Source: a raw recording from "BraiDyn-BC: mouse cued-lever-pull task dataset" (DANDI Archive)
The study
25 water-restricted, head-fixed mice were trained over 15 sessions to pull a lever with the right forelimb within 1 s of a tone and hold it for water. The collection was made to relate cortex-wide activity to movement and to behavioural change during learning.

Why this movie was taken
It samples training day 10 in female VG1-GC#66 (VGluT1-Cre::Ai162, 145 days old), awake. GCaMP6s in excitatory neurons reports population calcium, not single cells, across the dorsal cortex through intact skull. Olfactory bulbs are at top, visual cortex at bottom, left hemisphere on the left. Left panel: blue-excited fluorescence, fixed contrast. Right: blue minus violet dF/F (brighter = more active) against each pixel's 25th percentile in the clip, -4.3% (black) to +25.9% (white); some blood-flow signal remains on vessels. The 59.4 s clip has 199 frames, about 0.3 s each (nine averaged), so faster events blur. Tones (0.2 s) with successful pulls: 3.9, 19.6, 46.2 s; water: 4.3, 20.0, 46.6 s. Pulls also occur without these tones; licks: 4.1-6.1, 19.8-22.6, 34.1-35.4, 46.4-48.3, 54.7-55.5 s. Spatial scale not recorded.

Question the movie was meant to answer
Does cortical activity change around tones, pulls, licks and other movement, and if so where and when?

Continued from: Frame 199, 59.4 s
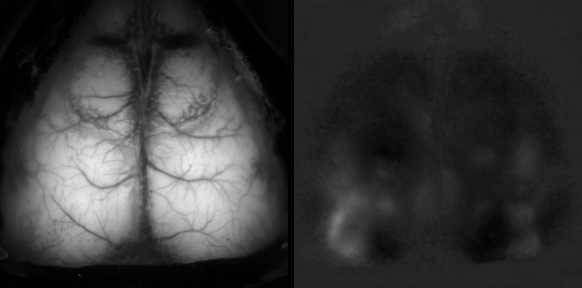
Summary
Excitatory neurons across dorsal cortex moved between a few recurring population states, usually on both sides; callosal, thalamic and arousal-related inputs probably link them.

- Sensorimotor: paired likely limb areas, with anterolateral extensions, reached 13-24% in all five bouts of combined pulling and licking: three rewarded (4.2-6.6, 20.1-24.0, 46.5-49.5 s) and two uncued (34.2-36.0, 54.6-56.4 s). Weaker rises, mostly 4-12%, followed most lever pulls without licking (8.7, 26.7, 41.4, 42.9, 51.6 s), and some came with no recorded pull (44.4, 58.2 s).
- Frontal-lateral: frontal motor cortex burst at 1.5 and 30.6 s, and weakly at 12.3 s, with lateral, probably whisker or face, cortex, while limb areas rose less or stayed low. The same mouse's two resting recordings contain similar patterns.
- Posterior: visual cortex led or peaked at 1.2, 17.1, 31.8, 33.6, 41.4 and 47.1 s, often more on one side.
- Lulls: much of cortex fell to or below reference at 3.3, 8.1, 15.0, 18.9, 32.4, 45.6 and 50.1 s.

Foci that rebounded after fading show renewed firing. Falls within 0.3-0.6 s were as fast in blue fluorescence with little violet change, and similar half-decays are reported for a GCaMP6s line [PMC4177405], so they mostly reflect calcium. The sinus flares track pulling and licking and probably reflect blood or motion; the late growth of the right limb focus in trials one and three depends on the blood-flow correction.

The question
Yes for movement, only partly for its separate causes. Activity rose broadly at all three tone-pull-lick sequences, beginning in or just after the tone's frame (3.9-4.2, 19.8, 46.2-46.5 s), then concentrated in sensorimotor cortex on both sides until just after licking stopped. Both uncued pull-and-lick bouts showed a similar pattern, so neither tone nor water is required. These five bouts coincide with the highest body movement in the clip. Thirteen pulls or bouts without licking were followed on average by a limb-area rise of about 4 percentage points, more than at randomly chosen times, against 12-17 points with licking added; licking, longer pulling and body movement cannot be separated here.

Within a trial, tone, pull, lick, water and arousal overlap within about two frames. No consistent left bias was seen: probable left forelimb cortex was stronger in trials one and three, the sides were equal in trial two, and the right was stronger in the uncued bout at 55.2 s. Large changes without recorded pulls or licks (1.5, 33.6, 44.1, 58.2 s) also limit inference from three trials.

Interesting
1. Left and right visual cortex often diverge. One side is active while the other is low (33.6, 39.9 s), and the low side may rebound strongly (right, 41.4 s). The 33.6 s rebound came at the lowest body movement; the 41.4 s one followed a pull. Eye movements, uneven visual input or spontaneous alternation could explain this. I am fairly confident of the pattern, not the cause. Pupil tracking, darkness and callosal silencing would test it.

2. Limb areas respond less, or later, in frontal-lateral bursts (1.5, 12.3, 30.6 s). Whisking or orienting may recruit a network that competes with limb cortex, perhaps through inhibition. Confidence that this is calcium is good, since blue fluorescence rises equally without much violet change; confidence in the cause is low. Brief symmetric frontal flashes also occur as epileptiform events in some GCaMP6 lines, mostly of other genotypes [PMC5604087]. Whisker and paw video, local field potentials and interneuron imaging would help.

3. Both olfactory bulbs rise late. They peak 0.6-1.1 s after the last lick in all five pull-and-lick bouts (7.2, 23.4, 36.0, 48.9, 56.1 s), and also rise without licking (31.2, 41.4 s). Sniffing or arousal could drive mitral and tufted cells. Confidence in the timing is good, but low for a neural cause, since violet light appears to brighten there too. Recording respiration, blocking the nostrils and imaging blood volume would distinguish these.

